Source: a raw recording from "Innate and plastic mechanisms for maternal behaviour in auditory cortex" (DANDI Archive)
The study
The authors image calcium in excitatory or inhibitory neurons of the auditory cortex of female mice during pure tones, recorded pup distress calls, and calls morphed to be faster or slower. They ask how much of the cortex's sensitivity to pup calls is innate, and how experience with pups and oxytocin shape it.

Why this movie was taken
It is one of many recordings, collected to compare responses across call tempos, animals and stages of pup experience. NV57 is a C57BL/6 virgin female, imaged here while pup-naive, before co-housing with a mother and litter. Tempo-morphed pup calls (changed interval between syllables) were played, but sound times are not stored, so no brightening can be matched to a call. Two-photon imaging in vivo of a calcium indicator (name not given) in excitatory neurons; a cell brightens as calcium rises with firing. One grey panel, 232 frames about 0.256 s apart, 0 to 59.14 s, excerpted from raw frames 640-873 of 1220. Running mean of 3 frames (0.8 s), light smoothing and fixed contrast; fast events are blurred. Motion and bleaching are not corrected, so shifts of the whole picture may be movement. Scale not recorded; orientation may be rotated or mirrored. The excerpt was not chosen for its content and may be uneventful.

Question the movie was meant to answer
Do excitatory neurons of a pup-naive female's auditory cortex change in calcium while morphed pup calls are played, and if so which cells, when and how strongly?

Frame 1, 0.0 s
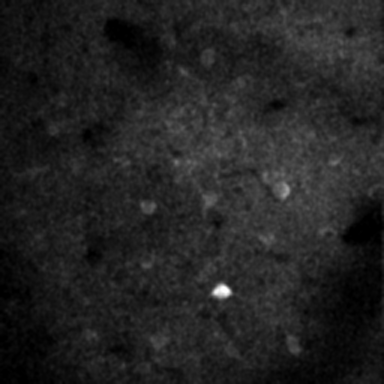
These are excitatory neurons of the auditory cortex in a living, pup-naive virgin mouse, each carrying a calcium indicator. When such a cell spikes, voltage-gated channels admit calcium; the indicator binds it and brightens, then dims over perhaps a second or so as pumps and buffers clear it. Thalamic and recurrent cortical input drives these cells while local inhibition restrains them, and in other auditory cortex recordings only a small fraction responds to any one sound. The experiment asks whether pup calls with altered syllable intervals recruit such cells before the female has any maternal experience.

At the start, most of the population looks quiet: about ten somata stand faintly above a diffuse neuropil of labelled dendrites and axons, some as rings, as expected when indicator is kept out of the nucleus. The elongated dark gaps are probably blood vessels, which hold no indicator and shadow tissue beneath them. One compact soma far outshines its neighbours, with tapering corners that suggest emerging processes. It may be firing strongly, or it may be overfilled with indicator or unhealthy, with chronically high calcium; one frame cannot tell. If it dims over the coming seconds, activity becomes more likely; a steady glow would favour the latter.

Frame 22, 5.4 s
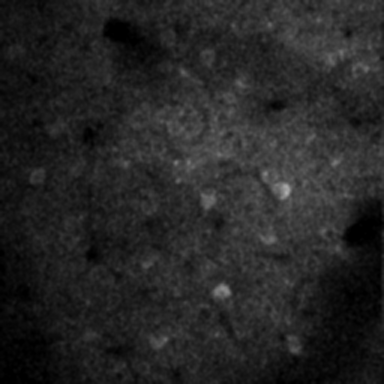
The brightest neuron is clearing calcium after firing. Its soma dims at nearly every step across these 5 s, losing half its signal in about 3.6 s, until a darker centre, probably the nucleus, begins to show, while the vessel shadows stay put, so tissue drift is unlikely to be the cause. This favours activity over the overfilled or unhealthy cell I considered earlier. The fall is slower than the second or so I quoted, so a strong burst probably loaded the cell heavily, or its firing tapered off rather than stopping.

Three other neurons brighten almost together. The ring-shaped neighbour touching the steadily bright round cell rises from about 1.3 s; a soma near the upper right and one higher up with a thin process, probably a dendrite carrying calcium too, peak by 2.3 s. All three fade by about 3.3 s, and the round cell does not brighten with them. That coincidence suggests shared input, from a call or from spontaneous network activity; without sound times, these frames cannot separate the two. Separately, the fainter soma left of centre loses its signal within about 2 s, and by 5.4 s a soma near the left edge stands out more clearly.

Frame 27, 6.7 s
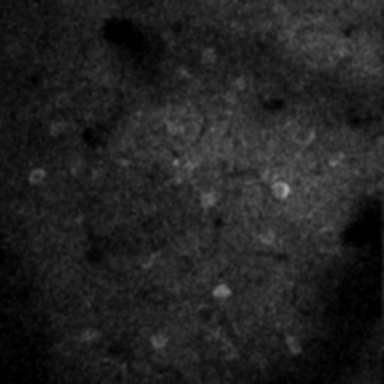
The brightest neuron keeps clearing calcium. Its soma continues the smooth decline it has followed since the start, while the round cell and the central soma hold steady, so loss of focus is an unlikely cause of the fall. A neuron near the left edge may meanwhile be firing modestly: its ring keeps the contour it had before but gains about half again in signal between 5.1 and 6.1 s.

The tissue has probably also moved slightly in depth, and I would not read the weaker changes as firing. From about 5.9 s the round cell becomes a clearer ring around a dark nucleus, while its neighbour and the cells at the upper right fade. A thin curved profile appears between them, the brightest soma loses the dark notch I took for its nucleus, and the narrow shadow below it, probably a capillary, begins to weaken. Firing could brighten or dim cells, but it would not reshape a vessel shadow at the same time. Breathing or a body movement could displace the cortex this way, and it may add to the left-edge cell's brightening.

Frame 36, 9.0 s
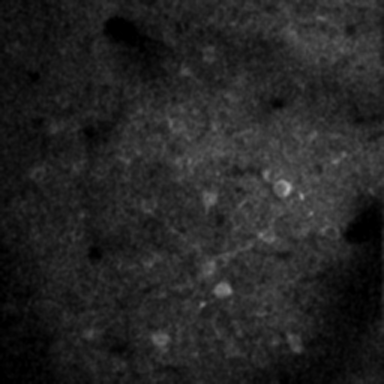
The neuron just above the formerly brightest cell probably fires here and loads its dendrites. Until about 8.2 s the population is fairly steady, with the left-edge neuron slowly fading. Then, within about 0.8 s, this soma roughly triples its signal. A long thin process extends from it past the soma below the steadily bright round cell, and a fainter one runs the other way, toward the neuron left of the central soma. Back-propagating spikes probably opened calcium channels along both. Small bright spots, perhaps cut neurites of active cells, appear beside the round cell and beside the formerly brightest soma.

The picture jolts sideways by a small fraction of a soma width in the same steps, and a ring-shaped soma emerges near the large vessel, so a body movement probably coincides and may shift the plane slightly. It cannot easily explain the whole pattern, because the round cell, the central soma and the nearby capillary shadow change little. The test is the decay: calcium should fall over a second or so, faster in thin processes than in the soma, whereas a refocused process should stay until the tissue moves back.

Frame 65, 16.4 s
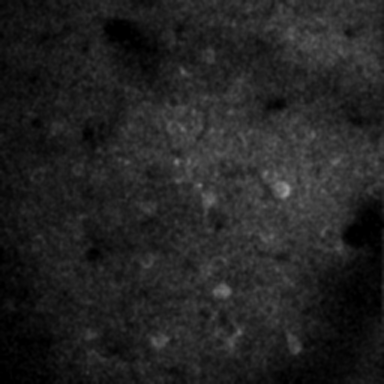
The small neuron touching the steadily bright round cell probably fires here in two bouts. Its soma gains signal at about 11.8 s, dips, then stands out as a ring with a short side process at 13.8 s, and has largely faded by 15.1 s. The upper-right soma brightens in both bouts and the soma with the thin process does so more weakly; these are the same three cells that brightened together near 2 s, so they probably share a drive, whether or not calls supply it. The round cell and the nearby vessel shadows change far less, so a calcium rise fits better than movement, though a small depth shift could add to it.

The neuron just above the formerly brightest soma passes the decay test. Its long process is almost gone by 10.0 s and the nearby spots by about 10.8 s, while its soma fades over about 2 s and is still falling after the sideways shift has reversed. Thin dendrites have more membrane per volume, so pumps can clear them sooner; a return of the plane may have hastened the loss. Other brief bright neurites, and a branched profile emerging below the formerly brightest soma, remain ambiguous.

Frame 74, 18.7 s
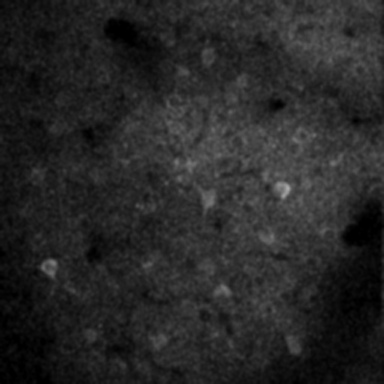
A second neuron near the left edge, silent until now, has probably just fired a strong burst, a clearer calcium event than the small cell's rise. It is barely detectable at 17.9 s, then appears by 18.4 s as a bright ring around a dark nucleus, and is still bright at 18.7 s with a short process below. Spiking can load cytoplasm this fast, and the averaging means the true onset may be sharper. Nearby vessel shadows and most other somata change little across that step, so refocusing alone is an unlikely cause. It lies several soma widths from the left-edge neuron seen earlier, which stays faint here, so it is a different cell.

A smaller depth shift probably runs alongside. The branched profile disappears, the round cell and the formerly brightest soma become notched, and the central soma shows tapering processes, probably dendrites. Whether a call drove the left-edge burst remains unknown; its decay will be the next test.

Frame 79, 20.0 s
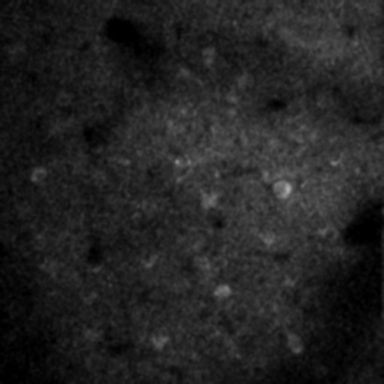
The second left-edge neuron passes the decay test, though not cleanly. Its soma weakens at each step from 18.9 s and is nearly lost by 20.0 s, about a second's fall, as expected if firing stopped and pumps and buffers cleared its calcium. Its ring also blurs into a solid profile on the way down, so movement out of focus may exaggerate the loss.

The first left-edge neuron, the one prominent near 6 s, returns as a clear ring from about 19.2 s, doubling its signal as the other falls. It may have fired again, but a depth shift is visible elsewhere: the round cell and the formerly brightest soma lose their notches, while the central soma trades its lower process for a ragged outline. Firing and refocusing remain inseparable for this cell.

A briefer candidate is the ring-shaped neuron at upper right, which strengthens slightly by 19.5 s and fades within half a second. A small calcium transient could do this, but the concurrent shift leaves it uncertain.

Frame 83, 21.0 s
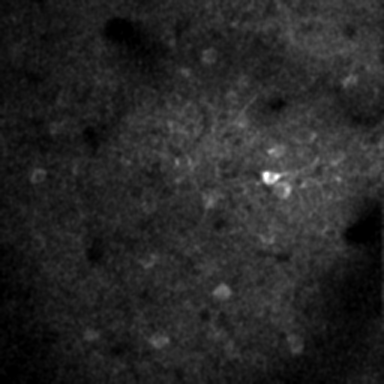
The small neuron touching the round cell has fired its strongest burst yet, the clearest calcium event so far. Its soma is barely visible through 20.5 s, bright by 20.7 s and brighter still at 21.0 s, outshining every other cell, while the round cell it touches shows no comparable rise. Refocusing alone could hardly do that. Its dark centre remains, as expected if calcium is reported mainly from cytoplasm.

A tapering dendrite also emerges from the soma. Back-propagating spikes probably open calcium channels along it; they travel in milliseconds, so its gradual appearance reflects building signal, not visible spread. The short side process at 13.8 s was probably its base.

A soma just above brightens in the same step, and so do the upper-right soma and the one whose thin process runs beside the small vessel. The last two also rose with this neuron near 2 s and near 12-14 s, so a shared input probably recruits them as a group. In other auditory cortex recordings both sounds and ongoing activity engage such assemblies (PMC9534770), so the coincidence does not show that a call was heard. A process below the central soma is less certain, since a small depth shift could expose it.

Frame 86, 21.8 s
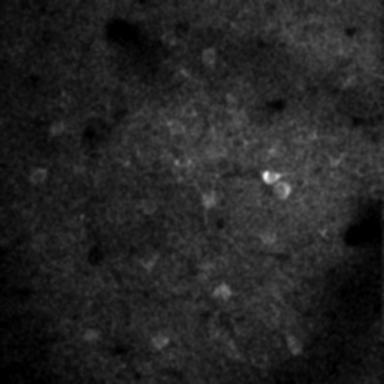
The small neuron has stopped its burst, or slowed it, and is now clearing calcium. Its soma peaks at 21.2 s, then dims over the next half second, its dark nuclear centre widening, yet it remains the brightest cell. The round cell it touches barely changes, so the decline is not simply a loss of focus.

The dendrite fades sooner: clear at 21.2 s, it is only a stub by 21.8 s. Thin dendrites have more membrane per volume, so their pumps can clear calcium faster than the soma's, but this one may also have left the plane, as the formerly brightest soma regains its notch and the capillary shadow thins.

The soma just above, the one at upper right and the one with the process near the small vessel all peak in the same step, 21.2 s, and then fade. That process and its soma have the form they took near 2 s, so this is a recruited neuron rather than a refocused neurite. Four cells rising and falling in step, beside a steady round cell, make a brief shared network event the best reading, with any depth shift adding little.

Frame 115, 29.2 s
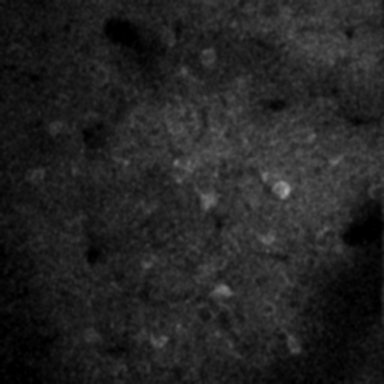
The small neuron finishes clearing its calcium and shows no comparable burst for the rest of this interval. Most of its signal is gone by 23.0 s and its dendrite no longer stands out. By 24.3 s only a faint rim remains, which lingers with little change to 29.2 s and is probably resting indicator signal. The round cell it touches stays bright throughout, so its decline is real clearance, and the round cell's glow probably reflects high indicator content or steady calcium rather than bursts.

A different neuron then takes a turn. A soma in the upper central neuropil, only a weak outline before, becomes a clear ring around a dark nucleus at 24.3 s, is much weaker by 25.6 s and nearly lost by 26.6 s. Its neighbours and the vessel shadows barely change, so a brief bout of spiking is likely. The neuron that began brightest also gains about half again in signal by 26.1 s and loses it within a second, perhaps a few spikes. A small spot beyond the nearby vessel at 26.6 s could be an active or refocused neurite.

Otherwise the population is quiet, with no repeat of the shared event near 21 s.

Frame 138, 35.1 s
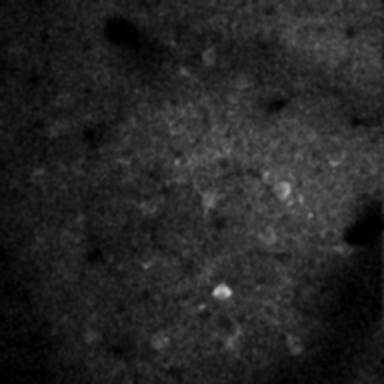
The neuron that outshone all others at the start has fired again, probably a strong burst. Its soma stays dim through 33.0 s, is the brightest cell by 34.1 s and is only slightly weaker at 35.1 s. The round cell and capillary shadow change little across that rise, so refocusing cannot easily explain it. The cell can evidently rest and reload, so its early glow was calcium from firing, not damage or overfilling. The shallow fall suggests that clearance has just begun or that some spiking continues.

A soma left of the central one also brightens at 34.1 s and partly fades by 35.1 s, possibly through shared input. The branched profile below the bursting neuron appears by 33.0 s, before the burst, so it is probably not that cell's dendrite filling with calcium.

The group active near 21 s stirs only faintly: the soma with the thin process brightens slightly at 32.0 s and the upper-right soma by 32.8 s. A thin branched neurite at the right stands out only near 31.2 s, either active or briefly in plane. By 35.1 s the spots beside the round cell, last seen near 9 s, begin to brighten again, while vessel shadows and quiet somata stay steady.

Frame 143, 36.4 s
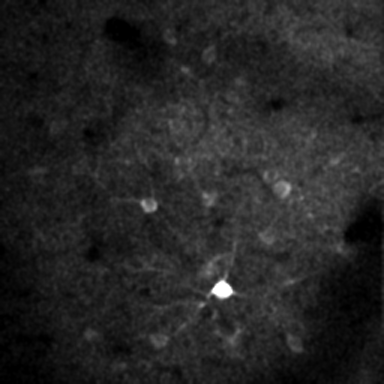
The neuron that fired near 34 s has fired a second, much stronger burst before clearing the first. Its soma declines slowly through 35.8 s, jumps by 36.1 s and exceeds the display range by 36.4 s, so its true peak and nucleus are hidden. Several dendrites emerge around it, one rising above the soma and others spreading to both sides, probably because back-propagating spikes opened calcium channels along them. The round cell changes little, so refocusing cannot explain this.

The soma left of the central one strengthens from 35.8 s into a bright ring with a thin side process. It also brightened during the 34 s burst, so this repeated pairing suggests shared input, from a call or spontaneous network activity. The averaging prevents deciding which cell led.

Beforehand, from 35.3 s, the neuron just above the burster probably fires. Its soma roughly doubles by 35.8 s, and the two long processes and the spots seen at 9.0 s brighten with it. The spots and the right-hand process are largely gone by 36.4 s, while the soma stays raised, as expected if thin structures clear calcium first. Vessel shadows and quiet somata hardly change, so this recurring pattern is better read as one neuron firing again than as a depth shift. Three neighbours thus become active within about a second.

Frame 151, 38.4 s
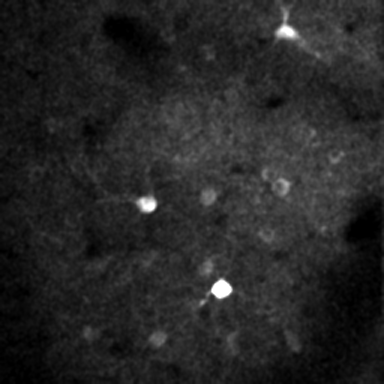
A third neuron, near the upper-right edge and previously undetectable, has joined in with a strong burst. Its processes emerge by 37.4 s around a faint soma, which then brightens through 38.4 s. Thin dendrites have more membrane per volume, so they can load calcium sooner than the soma, though movement into the plane may contribute. Nothing else nearby brightens comparably, so real firing is likely.

The soma left of the central one dims until about 37.4 s, then is reloaded more strongly by 38.1 s, overlapping the newcomer's rise. Shared input may recruit both, but its pairing with the lower burster cannot be tested now: that soma stays beyond the display range, hiding whether it still fires or clears slowly. The burster's dendrites largely fade by 37.4 s, probably clearing faster than the soma, leaving a stub.

A depth shift also runs through this interval: the round cell becomes a clearer ring and the central soma smooths into a disc. It may therefore exaggerate the dendritic loss.

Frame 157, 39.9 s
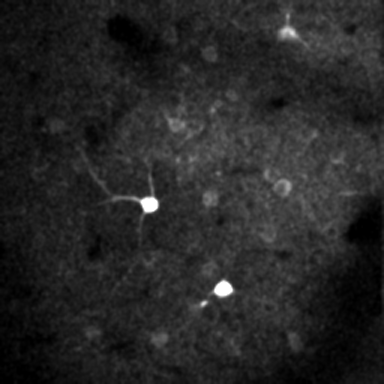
The neuron left of the central soma has fired its strongest burst yet, before clearing the last one. Its soma eases slightly until 38.9 s, jumps by 39.2 s and then exceeds the display range. Its dendrites fill out by 39.4-39.7 s: a thick one that forks, one rising and a fainter one descending. Back-propagating spikes probably opened calcium channels along them. The round cell changes little, so refocusing alone cannot explain this. Three loadings since 36 s, each stronger, suggest repeated drive whose calcium adds up faster than it is cleared.

The lower burster's soma still hides its course, but the bead on its process dims until 39.2 s, then brightens by 39.7 s. That may be renewed firing alongside its partner, though the bead could also have refocused. The upper-right neuron instead clears calcium, dimming throughout, so it did not join this burst.

A faint soma and neurites emerge in the upper central neuropil from 39.4 s. They may be recruited cells, but the soma above the lower burster fades and a neurite appears near the large vessel, so a depth shift probably contributes.

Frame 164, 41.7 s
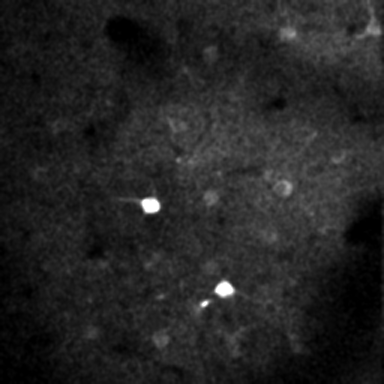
The neuron left of the central soma has probably ended its burst, and its dendrites are clearing calcium ahead of its soma. They hold until about 40.5 s, then the far branch and the descending dendrite disappear; by 41.7 s the rising one is nearly lost and only a thin length of the thick one remains. The soma stays beyond the display range, so any decline there is hidden.

The lower burster probably did fire again. Its bead stays bright, and a dendrite on the opposite side emerges by 40.2 s and then largely fades by 41.5 s, which strengthens the pairing with its partner, though refocusing could contribute.

At the far upper-right corner, another neuron appears from about 41.2 s, brightening through 41.7 s with processes extending from its soma, while the earlier upper-right neuron keeps dimming. That probably marks a new burst. However, the branched profile below the lower burster returns in the same steps, so a depth shift may exaggerate both this rise and the dendritic losses.

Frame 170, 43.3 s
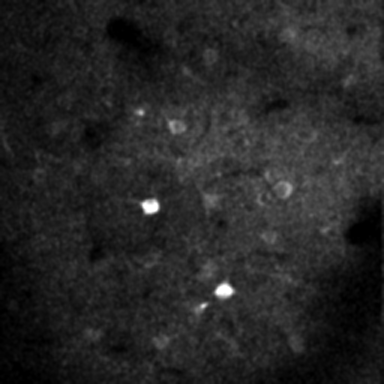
Both strong bursters are probably now clearing calcium, with no sign of a new burst. The soma left of the central one comes back within the display range at its upper edge from about 42.8 s, where a dark notch, perhaps its nucleus, opens, and its remaining dendrite dwindles to a faint stub. The lower burster's bead dims steadily after 42.2 s, and its opposite dendrite, visible farther out at 42.0 s, is soon lost. The somata stay bright longer, probably because their larger volume clears more slowly.

The far-corner neuron fades smoothly from its peak at 41.7 s, losing half its signal by about 42.3 s and nearly all by 43.3 s. That abrupt rise and decay over about a second is the course expected of calcium, which supports a real burst.

A depth shift overlaps the decline from about 42.5 s: the central soma regains tapering processes, a ring emerges beside the round cell and the nearby capillary shadow lengthens. It may exaggerate the losses. In the upper central neuropil, a soma becomes a bright ring from 42.8 s and a nearby spot brightens through 43.3 s. The soma is probably the one active near 24 s, but firing and refocusing remain inseparable here.

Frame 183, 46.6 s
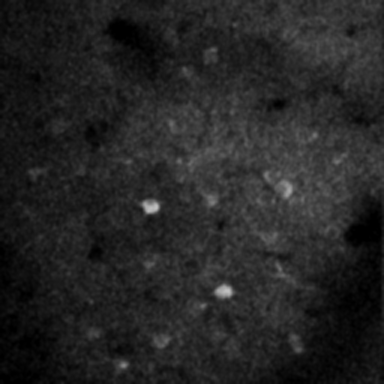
Both strong bursters are now visibly clearing calcium, with no clear new burst. Each soma falls back within the display range by about 45.6 s and keeps dimming to 46.6 s, yet both still outshine the other cells. Such slow recovery probably reflects heavy calcium loading, with buffers and indicator releasing it gradually, though low-rate firing could prolong it. The lower burster's bead brightens again at 43.8-44.3 s before fading to a trace, so its decline was less steady than I described; a few more spikes or refocusing could explain that.

In the upper central neuropil, the ring-shaped soma loses its signal by 44.3 s, its nearby spot sooner, as after a brief bout of firing.

The upper-right soma of the group active near 21 s brightens from 44.0 s, peaks at 44.5 s and largely fades by 45.8 s. The soma with the thin process rises only weakly and the round cell's small neighbour not at all, so the group does not always act as a whole. A spot beside the round cell, on the opposite side from those seen at 9.0 and 35.3 s, peaks at 45.1 s and is nearly gone a second later, as a small active neurite would be. A soma or neurite near the lower edge brightens by 46.1 s, another possible brief transient.

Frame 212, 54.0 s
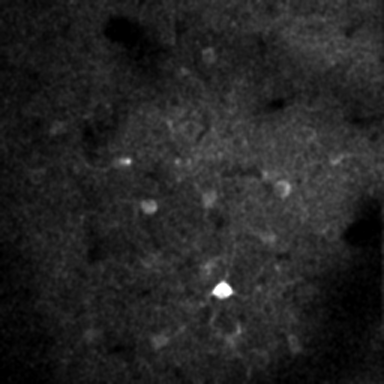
The two strong bursters part ways. The neuron left of the central soma is reloaded from 47.4 s, exceeds the display range from about 47.9 to 52.5 s with its thin side process visible, then clears and is an ordinary round soma by 54.0 s. The lower burster takes only a small step up near 50 s, then fires strongly from 53.8 s, exceeding the display range by 54.0 s with a thin dendrite rising above it. Its partner does not join, so any shared input drives them only sometimes.

The neuron just above fires first, its soma rising threefold between 46.6 and 47.6 s. Its long processes and the spots beside the round cell brighten with it, as at 9.0 and 35.3 s; the spots fade within about 1.5 s while the soma stays raised to 49.4 s. A small shift of the tissue may contribute.

Near 52 s the round cell's small neighbour fires, tripling its signal, and the upper-right soma and the one with the thin process rise briefly beside it: the group seen near 2, 12-14 and 21 s is active again.

The bead near the lower burster peaks at 49.4 s while that soma dims, and is nearly lost during the burst, so it probably belongs to another cell or reports local dendritic calcium. At 54.0 s a bright spot on a long curved neurite appears to the left, probably active.

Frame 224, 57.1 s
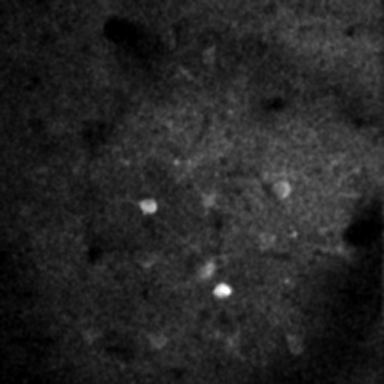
The neuron just above the lower burster fires a brief burst that loads its dendrites with calcium, its clearest yet. Between 55.6 and 56.1 s its soma doubles in signal and two long processes appear, one reaching toward the soma left of the central one, the other toward the round cell. These are the processes seen at 9.0, 35.3 and 47.4 s; the left one was already visible at 9.0 s, when the neuron it reaches toward was quiet, so both probably belong to this cell. The spots beside the round cell do not return, so they are separate structures. The round cell and central soma change little, so refocusing alone is unlikely. By 57.1 s the right-hand process has lost about four fifths of its signal while the soma keeps about two thirds, consistent with faster dendritic clearance. Their course near other somata does not establish synapses.

The neuron left of the central soma brightens by 55.0 s, peaks near 55.6 s and then clears. I therefore qualify my statement that it did not join: it followed the lower burster by about a second. Shared drive with different delays is possible, as is coincidence. The lower burster loses its rising dendrite first, then visibly clears its soma from 56.6 s.

The spot on the curved neurite fades within about 1.5 s, supporting local activity.

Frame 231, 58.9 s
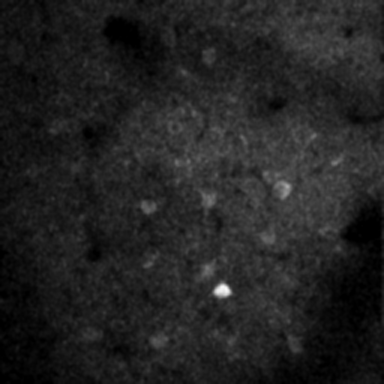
The recently active neurons recover at different rates. The neuron left of the central soma clears most of its calcium, dimming step by step until a dark notch shows and it resembles its quiet neighbours by 58.9 s. The soma above the lower burster fades more gradually, with no return of its long processes, so neither shows a new burst.

The lower burster does not follow. Its soma regains a broader bright core by 57.6-57.9 s and falls only slightly by 58.9 s, so the clearance I reported from 56.6 s paused. A few more spikes could be topping up its calcium, with heavy indicator loading slowing the fall, though refocusing may contribute.

The tissue probably shifts in depth around 58 s: the neurite beside the large vessel disappears, other neurites emerge at the upper right, and a curved vessel shadow appears at the right edge. I would not count these neurites as newly active. With no sound times, the recovery cannot be tied to a call ending.

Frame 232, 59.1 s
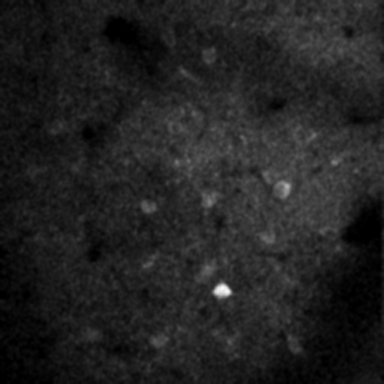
The network stays quiet over this last quarter second, with no neuron starting a burst. The lower burster remains by far the brightest cell and barely dims, so its calcium is still well above the low level it showed before 34 s, and its recovery outlasts the movie. The soma above it and the neuron left of the central soma hold near their faint levels. A neurite near the large vessel is again visible as a thin line while the curved vessel shadow at the right edge weakens, so the tissue is probably moving partly back in depth.

Over the minute, this pup-naive cortex shows sparse calcium activity that is only partly staggered. A few neurons burst repeatedly and some load their dendrites, while most stay near rest. One small group, the round cell's neighbour with the upper-right soma and the soma with the thin process, rose together near 2, 12-14, 21 and 52 s, which makes shared drive likely. The lower burster and its partner were sometimes active close together, a weaker case. Without sound times, the movie cannot show whether pup calls evoked any of this.

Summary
Excitatory neurons of the auditory cortex admit calcium through voltage-gated channels when they spike, and pumps and buffers then clear it. Thalamic and recurrent input drives them and inhibition restrains them, which probably keeps activity sparse. Over this minute most neurons stayed near rest while a few were active repeatedly. The lower burster began bright, dimmed smoothly, then fired near 34 s and more strongly at 36.4 s. A left-edge neuron, different from the one prominent near 6 s, probably fired at 18.7 s. The round cell's small neighbour rose near 2, 12-14, 21 and 52 s, each time together with an upper-right soma and a soma with a thin process. The neuron left of the central soma was loaded repeatedly from 34 to 39.9 s and again from 47.4 s. The neuron just above the lower burster probably fired near 9, 35.5, 47.5 and 56 s, loading the same two long processes each time. The lower burster fired again by 54.0 s and its partner peaked near 55.6 s; at 59.1 s the partner is near rest but the lower burster is not. The tissue shifts most clearly at 38-41 s, and smaller movements leave some weak changes uncertain.

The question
The movie answers it partly. Some excitatory neurons of this pup-naive female do change in calcium, sparsely. The clearest are the lower burster (bright at 0 s, dim at 18.7 s, bright again at 35.1, 43.3 and 59.1 s), its partner left of the central soma (faint at 35.1 s, saturated by 39.9 s, near rest at 59.1 s), the round cell's neighbour (strongest at 21.2 s, with weaker rises before and after) and the neuron above the lower burster (56.3 s). The left-edge neuron at 18.7 s is probable. Strength is only relative, because the strongest peaks exceed the display range. Without sound times, the movie cannot show that calls evoked any of this, nor test tempo preference or innateness.

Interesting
1. Three separate cells, the round cell's neighbour, the upper-right soma and the soma with the thin process, rose together four times, more often than shifting their traces in time would produce. They probably share a drive: a repeated call, ongoing assembly activity or arousal. In awake mice, sound-evoked and ongoing assemblies in auditory cortex differ (PMC9534770), so recurrence alone does not identify a call. Confidence is high that they coincide and low about why. The lower burster and its partner overlap less consistently. Align motion-corrected traces with recovered sound times and compare silent periods.

2. Dendrites filled during bursts and faded before their somata. In the neuron above the lower burster, which stays within the display range, a process lost about four fifths of its signal by 57.1 s while the soma kept about two thirds; the small neighbour did likewise at 21.2-21.8 s. This could reflect back-propagating spikes with faster clearance in thin processes. Confidence is fairly high for the timing and low for the mechanism. Fast volumetric imaging with a calcium-independent structural label would separate clearance from movement.

3. The lower burster stayed beyond the display range for about 8 s from 36.1 s and was still loaded at 59.1 s. Continued firing, heavy loading or high indicator content could prolong its signal. Confidence is high that it persists and low about why. Cell-attached recording during imaging would show whether spikes continue.

